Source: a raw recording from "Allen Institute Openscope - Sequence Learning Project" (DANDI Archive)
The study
Head-fixed mice on a running wheel passively watch three 2 s greyscale natural movie clips (A, B, C) while a multi-plane two-photon microscope images four visual cortical areas. It asks whether cortical neurons come to predict a learned sequence, and whether this is common to several areas.

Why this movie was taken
It is one of many recordings, not chosen for what it shows, and may be uneventful. It is an excerpt of a training session, 28 min in, repeats 278-288 of 500 of A-B-C; two earlier training sessions are on record. Awake female mouse 686385, 164 days old, Cux2-CreERT2;Camk2a-tTA;Ai93; primary visual cortex (V1), 175 µm deep. GCaMP6f in upper-layer excitatory neurons brightens when a cell fires. Left: fluorescence. Right: same field as dF/F over each pixel's median in this clip, 0% black to +48% white; flickering speckle is noise. Pixels 1.2 µm; 142 frames over 59.26 s (about 0.42 s apart), each averaging 4 raw frames, smoothed; motion-corrected by the authors, no bleaching correction. Clips run back to back with no grey: A starts at 0.7 s and about every 6 s after, B 2 s and C 4 s later. Recorded running speed: near zero until about 39 s, 2-7 cm/s to 48 s, then 31-50 cm/s.

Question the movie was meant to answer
Does activity of V1 neurons vary with the clips of the trained sequence or with the animal's running, and in which cells?

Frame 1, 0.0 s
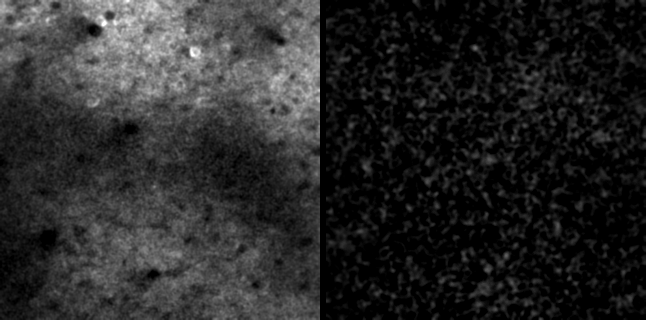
Layer 2/3 of V1 is filmed here as a mesh of excitatory neurons whose GCaMP6f brightens when spikes let calcium in. Most of the glow is neuropil, the tangle of dendrites and axons between cell bodies. A few somata stand out as bright rings because the sensor stays in the cytoplasm and largely out of the nucleus. The darkest spots and short streaks are probably blood vessels, which carry no sensor, while many smaller dark spots are probably weakly labelled or unlabelled cell bodies. The broad dim band is probably the shadow of a vessel nearer the surface, so dimness there does not mean silence.

In other work, these cells fire sparsely, each to particular visual features, and running often raises their gain through arousal-related neuromodulation and local inhibitory circuits. The excerpt can therefore set clip-locked firing, recurring every 6 s, against a change that follows the late running.

At this moment the mouse is still and clip C is in its last second. The network looks quiet: dF/F shows only faint speckle, with no soma clearly above it. The bright rings in the fluorescence have no strong counterpart there, so they report high baseline sensor or calcium rather than a burst of firing now.

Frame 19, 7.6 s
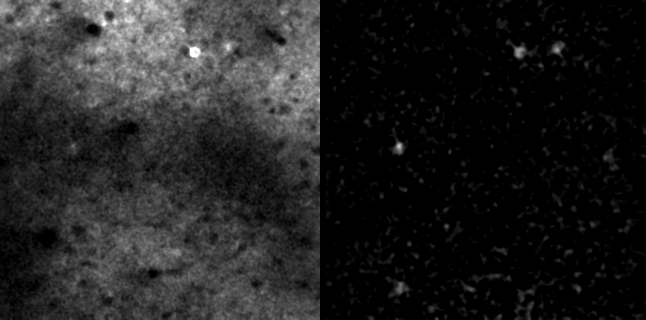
Single layer 2/3 neurons are firing in brief, sparse bursts, and the first repeat suggests that some are tied to the clips. About 0.6 s into clip A, at 1.3 s, three widely separated somata brighten: one strongly at the lower left, one in the shadowed band above it, one in the upper field. They are dark again by the end of A. All three are up again now, about 0.9 s into the next A, the lower-left cell much more weakly. Different cells brighten in between, one near the upper right corner during B and another in the upper field late in C.

The mouse is still, so running cannot explain this; a visual feature early in A probably drives these cells. Two passes could still coincide by chance. The bright ring neuron also rises above its baseline now but not in the first A, so it is less clearly clip-locked. The surrounding neuropil is slightly dimmer, so this is not a general rise in activity.

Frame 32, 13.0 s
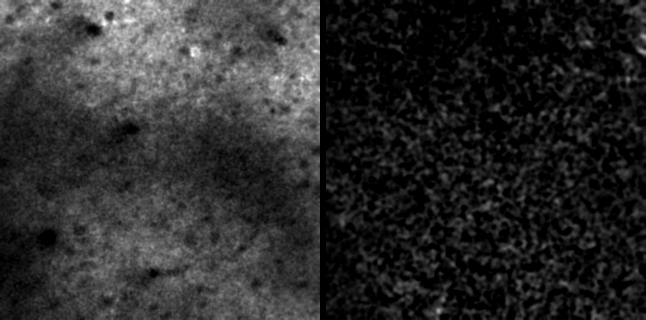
Sparse firing keeps passing from cell to cell, and the neurons that were up early in A stop before A ends. At 8.4 s, still in A, the lower-left cell, the shadowed-band cell and the bright ring neuron are back near their baseline. A soma about 8 µm from the upper-field cell is bright then, dark at 9.2 s and bright again at 10.1 s, so it fires in both A and B. Another soma near the lower right also fires late in A. Late in B, a lower-left ring and an upper-left soma beside a vessel fire strongly together, and an upper-left cell follows early in C.

Two upper-field cells fire strongly late in C, where both also fired in the previous pass (6.3 s), so a clip feature there already explains them better than chance. A source at the top edge again lights at the C-to-A change, as at 0.8 and 6.7 s.

The neuropil has brightened diffusely since 7.6 s. It was also raised around the earlier C-to-A changes and dim inside both A clips, so with the mouse still, shared visual drive fits better than a shift in arousal. Only 0.2 s into A now, the candidate early-A cells are quiet, before the 0.6 s at which they rose in the first A, so their locking is still untested.

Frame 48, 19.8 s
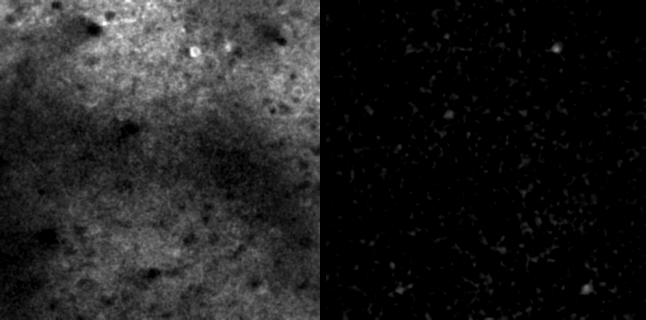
The early-A group of layer 2/3 neurons returns in both new A clips with the mouse still, so four passes now tie it to A. At 13.4 s, 0.6 s into A, the shadowed-band cell fires strongly and the upper-field cell weakly, without their lower-left partner. At 19.3 s, 0.5 s into the next A, all three fire together. Now, 1.0 s into A, only the upper-field cell is still up, and the lower-left cell is barely above noise. The bright ring neuron shows no clear rise in this A, which weakens its link. A lower-right soma is weakly up late in the previous A and again now; it lies about 20 µm from the one at 8.4 s, so it is probably a different cell.

Other cells fire in between. Late in B, a bright body with a tapering process lights up, as it did faintly late in the first two B clips, probably as calcium enters a dendrite with spikes. The upper-left early-C cell returns at 17.2 s. At the C-to-A change the top-edge source fires with a soma below the shadowed band.

The neuropil dims by 0.6 s into each A after being raised at the change, as in earlier passes, so this swing probably belongs to the clips rather than to a drifting state.

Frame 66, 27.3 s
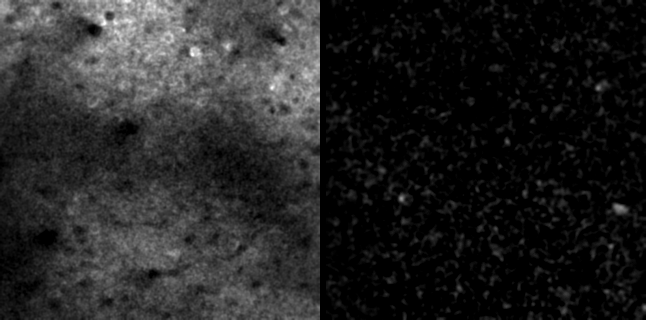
Layer 2/3 firing passes from one small group of neurons to another as the clips change, and several cells recur at similar points while the mouse is still. The upper-field cell beside the bright ring neuron fires strongly at 21.0 s, just into B, and again early in A at 25.6 s. By 26.1 s, late in A, the active source has moved about 8 µm to the soma seen at 8.4 and 10.1 s. These are probably two abutting neurons, the first driven in early A and early B, the second later in each clip. The shadowed-band, lower-left and bright ring neurons rise weakly with the first at 25.2-25.6 s, so the whole early-A group recurs and the ring neuron keeps a loose link to A.

Late in B the lower-left ring, the body with a process and, weakly, the upper-left soma beside a vessel return. The upper-left cell follows faintly early in C, one of the late-C pair at 24.4 s, and the top-edge source at 24.8 s, with two upper-field somata not seen before. So many returns at matching phases make clip drive a better explanation than chance.

A strong right-side cell joins late in A, and other cells are up now, early in B. The neuropil rises in B and late in C and dips in A, again following the clips.

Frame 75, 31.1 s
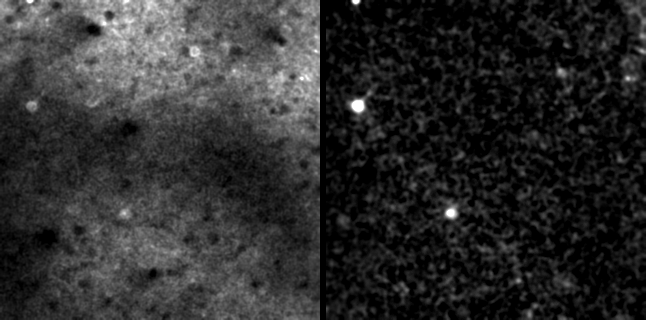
Layer 2/3 keeps handing its sparse firing from cell to cell as B gives way to C and then A, with the mouse still. The lower-left cell already up early in B peaks near mid-B and is off by 28.6 s. It lies about 45 µm from the late-B ring, which rises only weakly at 28.2 s, so it is a different neuron and may be firing spontaneously. Late in B, the upper-left soma beside a vessel fires very strongly, with thin processes faintly lit. It also fired late in B at 10.5 s and weakly at 22.3 s, so it is a recurring late-B cell of variable strength. A lower-central cell joins weakly; both are near baseline 0.8 s later, as expected of a short burst followed by calcium clearance.

C begins quietly, then a faint upper-left soma lights up beside the usual early-C cell. Late in C the recurring upper-field cell fires, with a partner that is not the usual one, and the top-edge source lights at the C-to-A change.

Now, 0.3 s into A, a far-left cell at the edge of the shadowed band fires strongly, calcium probably filling a dendrite too, with the soma below the band. The far-left cell was weakly up at this point in the last A and the soma fired here at 18.9 s, so both are candidates for the very start of A. The neuropil lifts, as at earlier C-to-A changes.

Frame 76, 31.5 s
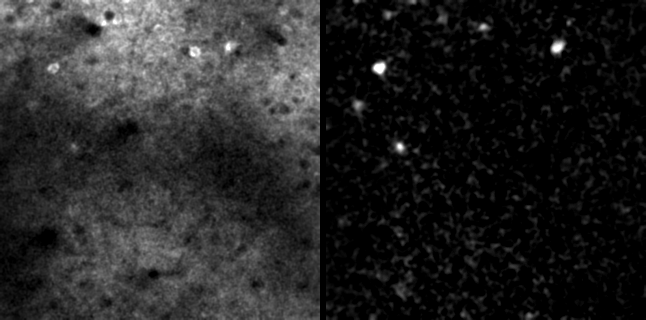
Firing passes from one group of layer 2/3 neurons to another within 0.4 s while the mouse is still, so this handover happens inside clip A rather than at a clip change. The far-left cell has dropped to a fraction of its peak and its dendrite is no longer clear, while the soma below the band is back at baseline. That fast fall suggests only a few spikes each, followed by calcium extrusion and release from GCaMP6f.

Now, 0.7 s into A, an upper-left soma, the shadowed-band cell about 70 µm from the far-left one, and the upper-field cell beside the bright ring neuron fire instead. The last two are the early-A cells, up 0.5-0.9 s into all five earlier A clips, so their tie to A is now strong. Their lower-left partner is barely above noise, so its response is probably unreliable. The upper-left soma was only faintly up early in C and may be firing spontaneously.

The bright ring neuron has not risen, but its earlier rises came at 0.8 s or later, so this does not count against its link to A. The neuropil lift has already gone, as by this point in earlier A clips.

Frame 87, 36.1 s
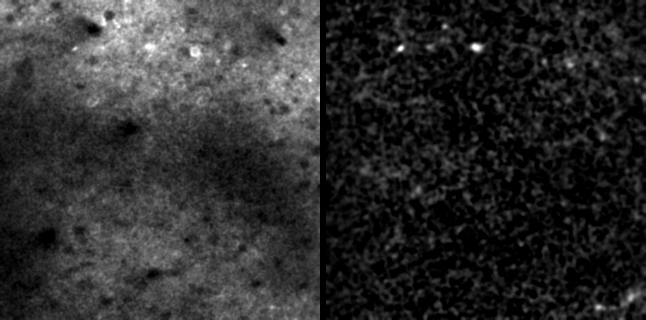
The layer 2/3 firing sequence largely repeats through A, B and C while the mouse is still, which strengthens the case for clip-locked drive. The bright ring neuron fires its strongest burst so far at 31.9 s, 1.1 s into A, close to its rises in two earlier A clips, so its link to A firms up although it skips some passes. Beside it, two sources about 8 µm apart alternate: the first early in A, the second late in A, the first again early in B, the second mid- to late B. The ring neuron stays put meanwhile, so they are probably two abutting neurons, each driven twice per sequence by different features.

Near the upper right corner, one cell fires mid-B and a neighbour late in B, echoing the corner responder of the first B. The upper-left body with a tapering process rises in B again. A strong cell at the lower right edge, up early in B, had been only weakly up at this point in the first B.

C again starts quietly with a faint upper-left signal. The shadowed-band cell fires at 35.7 s, mid-C, so it is not purely an A cell. Now, 1.3 s into C, the recurring late-C cell is bright, with an upper-left compact source that is not its earlier partner. The neuropil rises mid-B and late in C, as in earlier passes without running.

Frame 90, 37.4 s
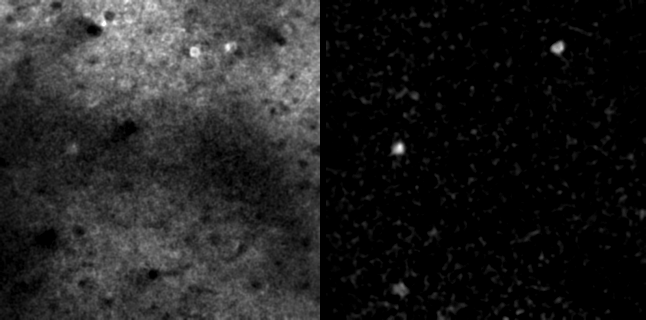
Layer 2/3 hands over from late C to the early-A group once more, with the mouse still. The late-C cell and its compact companion fade to little or nothing within 0.4 s, before C ends. The shadowed-band cell is already up 0.2 s into A and brightens further. By 0.6 s the upper-field cell beside the bright ring neuron has switched on abruptly, its dim centre marking a nucleus without sensor, and the lower-left cell rises weakly.

These are the early-A trio again. The shadowed-band and upper-field cells have now fired in seven A clips running, so a visual feature there probably drives them; the lower-left response is less reliable, and the band cell starts earlier than usual, so onsets vary. The bright ring neuron shows no rise. The top-edge source, the soma below the band and the far-left cell are missing from this C-to-A change, which shows that single responses can be skipped. A small source at the lower edge is up only at 37.0 s, as it was weakly early in A at 7.1 and 13.0 s.

The neuropil dims as these cells fire, as it has in earlier A clips, so they are not following a general rise. The mouse is still stationary, so running cannot explain their firing.

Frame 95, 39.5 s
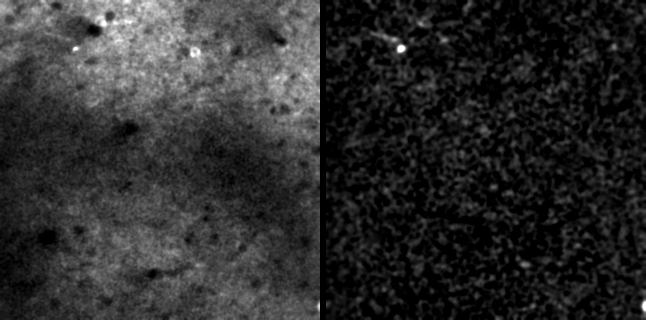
The early-A group shuts off while the mouse is still, and firing passes to other layer 2/3 cells before A ends. By 1.0 s into A the upper-field and lower-left cells are near baseline; the shadowed-band cell stays up and is gone by 38.2 s. The bright ring neuron rises faintly at 38.2 s, 1.4 s into A, keeping its loose link to A. A lower-central soma fires strongly then for a single frame, with no match to an earlier A responder.

The start of B is nearly silent. Now, 0.7 s into B, the lower-right-edge cell fires strongly at the same phase as in the last pass, making it a B candidate. A compact upper-left source with a thin process lights up too. It was weakly up at this point in the first B but also late in C at 36.1 s, so its tie to B is loose.

The neuropil lifts broadly around the time running begins. It has also risen near mid-B in earlier passes at rest, so clip drive alone could explain this; arousal may add to it. In other work, running onset raised even activity-independent fluorescence in this layer by about 1% [PMC12119086], so blood or movement could contribute as well.

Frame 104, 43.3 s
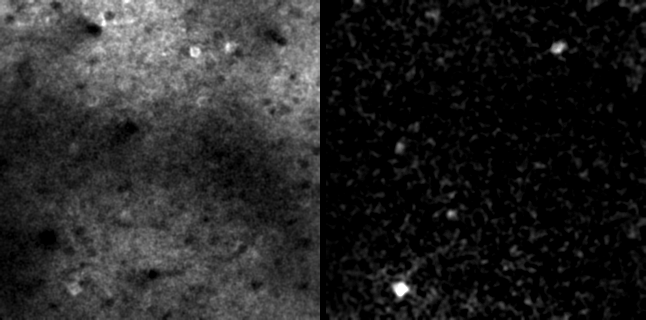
The early-A group fires again in slow running much as it did at rest, which strengthens its tie to the clip. About 0.5 s into A now, the lower-left cell is strongly active with a faint process, the upper-field cell beside the bright ring neuron is up and the shadowed-band cell is weaker. The lower-left cell was nearly this strong in the first pass, with the mouse still, so its return needs no running gain; variable reliability explains it as well.

Late in B, the upper-left body with branching processes fires, as in most earlier B clips. C opens less quietly than before: compact sources appear at the lower right, then two right-side somata and a small source below the shadowed band. The last was silent early in all six earlier C clips, at rest, so running or chance could have brought it up. The recurring late-C cell fires at 42.4 s, and the top-edge source and the soma below the band return at the C-to-A change.

Through most of B and C the neuropil is 1-4% brighter than at the same clip phases at rest, then is back in its resting range by the start of A. A modest arousal-related lift on top of the clip-linked swing is therefore possible, but a small plane or blood-volume change could do the same.

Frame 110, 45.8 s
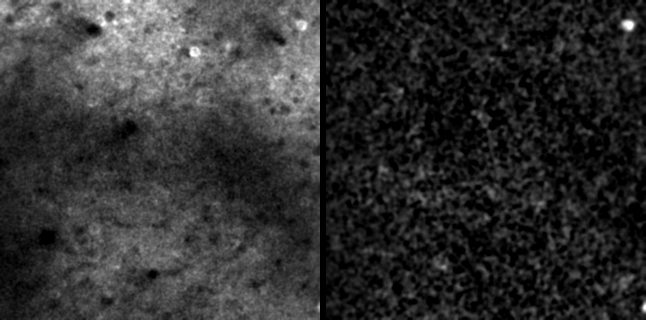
Layer 2/3 repeats its A-to-B handover during slow running. The bright ring neuron rises clearly but briefly at 43.7 s, 0.9 s into A, close to its rises at 0.8 to 1.3 s in three earlier A clips. Its link to A is therefore firm, though it skips some passes. The lower-left cell fades then, and a soma in the shadowed band fires late in A, peaking at 44.6 s, at the phase where it was weakly up at 8.4 s.

Beside the ring neuron, the active source shifts to its abutting neighbour late in A and back in early B, supporting two neurons with different tuning. The lower-right-edge cell fires strongly 0.6 s into B, its third early-B response in a row, and the cell near the upper right corner is strong now at mid-B, as before. Both fired at rest, so running is not required.

The neuropil climbs broadly through early B. It does so in B at rest as well, but it is now higher than in any resting B, so clip drive, with a contribution from arousal, blood volume or a focus shift, could explain it.

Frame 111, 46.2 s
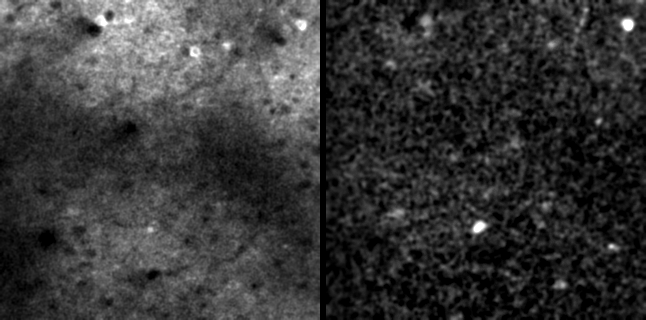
Layer 2/3 shifts from its mid-B to its late-B group within 0.4 s, 1.4 s into B, while the mouse runs slowly. A lower-central soma goes from near baseline to strong firing, too abruptly and locally to be a neuropil change. It lies about 40 µm from the lower-central cell of 28.6 s, so it is a different neuron, and it was only weakly up once before, early in C at 41.6 s. The upper-left soma beside a vessel rises weakly at its usual late-B phase, and the abutting neighbour beside the bright ring neuron also comes up.

The lower-right-edge cell has gone quiet, which supports a brief early-B response. The cell near the upper right corner stays strong, so its firing, or its calcium decay, outlasts mid-B. A thin, beaded process nearby also lights faintly, probably a dendrite whose soma is not identified.

The neuropil climbs further to its brightest so far, nearly 7% above its usual level, close to its mid-B peak in other passes but clearly higher. A slow-running effect may add to the clip drive, yet the abrupt cell turnover cannot be read from that broad rise.

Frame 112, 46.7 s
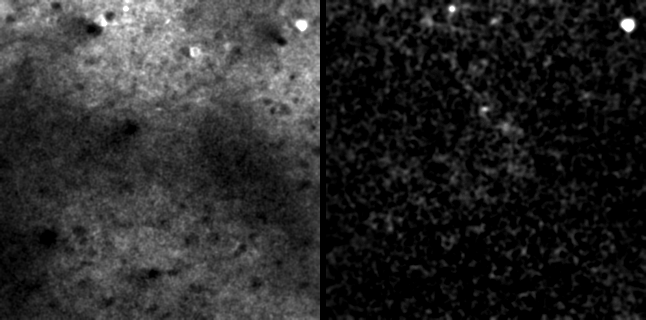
Layer 2/3 switches off most of its late-B group as B gives way to C, while the mouse still runs slowly. The lower-central soma falls from strong firing to near baseline within 0.4 s, and the abutting neighbour beside the bright ring neuron and a weak lower-left source also go dark; the upper-left soma beside a vessel keeps only a trace. Brief spiking followed by calcium clearance probably explains this.

The cell near the upper right corner instead brightens further, which favours continued firing over the lingering calcium considered at 46.2 s. A compact source at the upper edge switches on without precedent. Two weak sources appear along the top of the shadowed band, and one of them has lit at this B-to-C change in five earlier passes, from 4.6 s on, so it is a good candidate for a feature at the end of B.

Given visual delay, this activity still mostly reflects late B. The neuropil drops by about 5% of baseline, as it has at earlier B-to-C changes at rest, but stays somewhat above its resting level for this phase.

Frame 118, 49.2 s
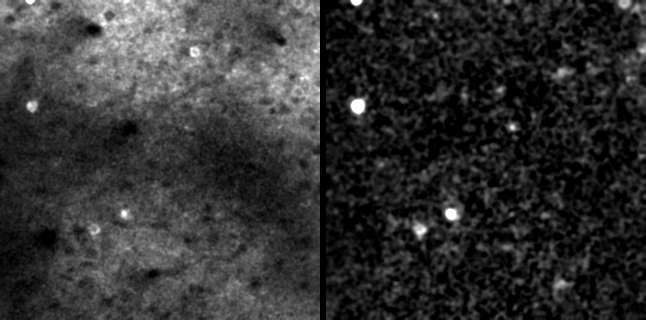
Layer 2/3 goes nearly silent mid-C, then re-enters late-C and early-A activity as the mouse breaks into fast running. The corner cell is almost dark by 47.1 s, so its burst ended with B. Among scattered lower-field cells early in C, the small source below the shadowed band returns, as in the last C; at rest it was silent at this phase. The upper-left early-C cell fires about as strongly as at 11.3 s.

By 47.9 s almost every cell is at baseline. The recurring late-C cell lights up at 48.3 s with a new compact source, and the top-edge source follows at the C-to-A change.

Now, 0.4 s into A, the far-left cell and the soma below the band fire very strongly, more so than at 31.1 s at rest; clip drive is the simplest explanation, and running may add gain. The soma below the band was already up as C gave way to A, as at 18.9 and 42.9 s, so it may answer the end of C or the very start of A. The lower-left ring, usually a late-B cell, fires out of its phase. The upper-field cell is not up yet. The neuropil is well above its resting level for this phase, which fits arousal, but one frame cannot exclude a focus shift.

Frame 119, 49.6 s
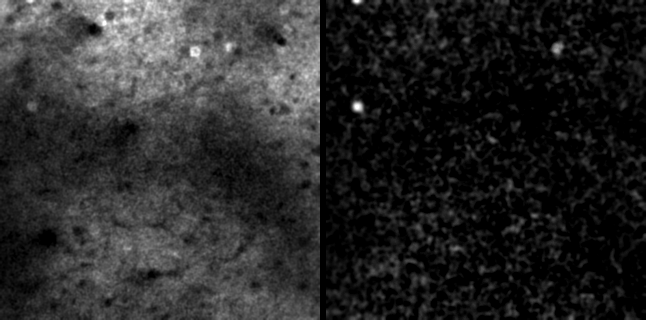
Layer 2/3 moves on to the next step of its early-A pattern during fast running, but with some of its usual members missing. Now, 0.8 s into A, the upper-field cell beside the bright ring neuron has switched on, while the far-left cell is fading but still well above baseline. The same order, far-left cell first, appeared at rest at 31.1-31.5 s, so that staggered timing can survive the change to fast running.

The usual shadowed-band cell, which fired early in all eight earlier A clips, is silent this time, and so is the lower-left cell. Running, a chance skip or a small change of plane could each explain the gap. Both lower-left somata that fired at 49.2 s fall close to baseline, probably as spiking stops and calcium is cleared, and the bright ring neuron shows no clear rise.

The neuropil dims broadly despite the fast running, as it does in A at rest, though it is still a few per cent above its resting level here. The dip therefore belongs to the clip, and a running-related lift, if real, sits on top of it.

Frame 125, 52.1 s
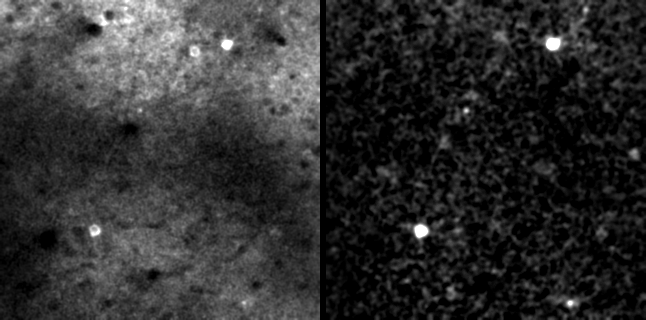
Layer 2/3 falls nearly silent late in A, then repeats much of its B sequence in fast running, so running neither abolishes the clip pattern nor drives all cells together. The far-left and upper-field cells are off by 50.0 s, and the soma deeper in the shadowed band rises faintly at 50.4 s, its usual late-A phase.

About 0.5 s into B, the lower-right-edge cell fires for the fourth pass in a row, with the upper-field cell. The corner cell, strong in the last three B clips, does not. Two compact lower-right sources are up at 51.7 s. Now, 1.3 s into B, the upper-field cell's abutting neighbour fires very strongly, supporting two differently tuned neurons. The lower-left ring of earlier late-B clips does too, more strongly than at rest; running gain is possible. The upper-left soma beside a vessel is not up yet, and the body with a process is again missing.

The neuropil dims markedly through the A-to-B change, then lifts, all during fast running. The same swing ran through the resting passes, so clip drive is its likeliest source, with blood volume or focus as weaker options. Its dip now returns to resting levels, so the earlier lift has not been sustained by faster running.

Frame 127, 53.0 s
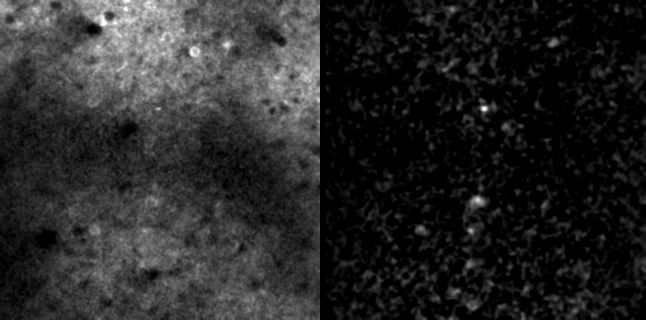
Layer 2/3 completes its late-B pattern and shuts most of it off as C begins, during fast running. At 52.5 s, 1.7 s into B, the upper-left soma beside a vessel fires strongly, as in most earlier late-B clips at rest and in slow running, so a clip feature there probably drives it with variable gain. A lower-central soma fires strongly with it. This one lies roughly 40 µm from the lower-central cells of 28.6 and 46.2 s; it was weakly up as B gave way to C at 16.8 s and strong once in A at 1.7 s, so its tie to late B is loose. A compact source near the upper-left soma lights up as it did at 46.7 s.

The abutting neighbour and the lower-left ring keep only traces now, 0.2 s into C, and the late-B cells are near baseline. Spiking probably stopped and calcium was cleared. A mid-field soma below the shadowed band comes up without precedent, beside the small source that has begun each C since running started. The tiny source at the band's top, perhaps a neurite, lights at the B-to-C change as in most earlier passes.

The neuropil dims broadly, as at earlier B-to-C changes at rest and in slow running. That repeat fits clip drive better than sustained arousal.

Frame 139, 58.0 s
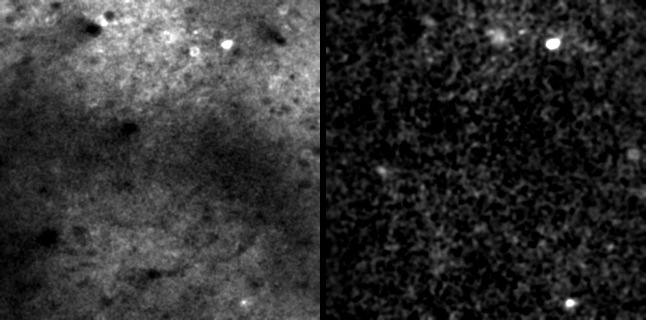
Layer 2/3 falls nearly silent mid-C, then runs its C-to-A and A-to-B handovers again in fast running. The recurring late-C cell fires at 54.2 s, the top-edge source as C ends, and the soma below the band with the far-left cell at 55.1 s, 0.3 s into A, all at their earlier phases. The shadowed-band and lower-left cells of the usual early-A group stay silent for a second pass.

The clearest handover is beside the bright ring neuron. The upper-field cell there fires strongly 0.7 s into A. Its abutting neighbour leads late in A, the first cell in early B, and the neighbour again now, 1.2 s into B. This alternation while the ring neuron stays put repeats earlier passes, so the two cells probably prefer different clip features; running may add gain. A soma in the shadowed band fires late in A, as before, and a lower-right soma is strong now, as it was mid-B at 52.1 s. The lower-right-edge and corner cells skip this B.

The neuropil is lowest mid-C and late in A, then lifts in B. With fast running throughout, and a similar swing at rest, clip drive fits better than arousal, though movement and blood-volume effects remain possible.

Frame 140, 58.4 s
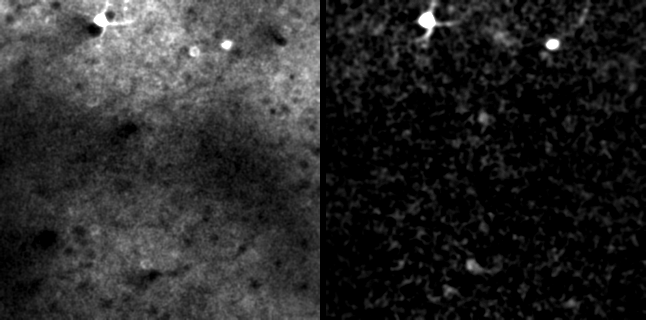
Layer 2/3 enters its late-B state again, 1.6 s into B and in fast running, as the upper-left soma beside a vessel jumps from near baseline to very strong firing within 0.4 s. Several of its processes light up with it, more clearly than in earlier passes, probably because a burst of spikes spreads back into the dendrites and opens calcium channels there. The same soma fired very strongly at this phase at rest, late in B at 28.6 s, so a clip feature with variable gain explains it better than running, although running may have enlarged this burst. The lower-central soma of 52.5 s joins, but only weakly this time.

The abutting neighbour beside the bright ring neuron stays strong, so its firing or calcium outlasts mid-B. The lower-right soma, by contrast, is almost dark again, as after a short burst. A weak source at the top of the shadowed band was also up late in the previous B.

The neuropil dims while this soma fires, so a general running-related rise cannot explain the burst.

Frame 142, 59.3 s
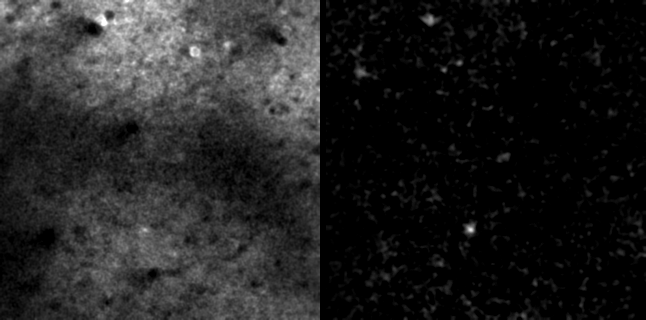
Layer 2/3 closes its late-B state again as C begins, in fast running. The upper-left soma beside a vessel is still strong at 58.8 s, right at the start of C, but its processes are already almost dark; thin dendrites, with more membrane per volume, usually clear calcium faster. The soma keeps only a trace now, a slower fall than in the last pass, as expected after a larger or longer burst. The abutting neighbour beside the bright ring neuron fades in step, and the lower-central soma was off first.

The compact source at the top of the shadowed band flashes at 58.8 s, as at most B-to-C changes since the first, at rest and in running, so it is clip-linked. Now the small source below the band is up, 0.5 s into C. It has fired early in all four C clips since running began and in none of the six before, so its clip response may need running, though time or a slight change of plane could also have brought it in.

The neuropil dims at this change, as at earlier ones at rest and in running. Overall, clip phase sets when most recurring cells fire, while running may change which cells join; any running gain remains unproven.

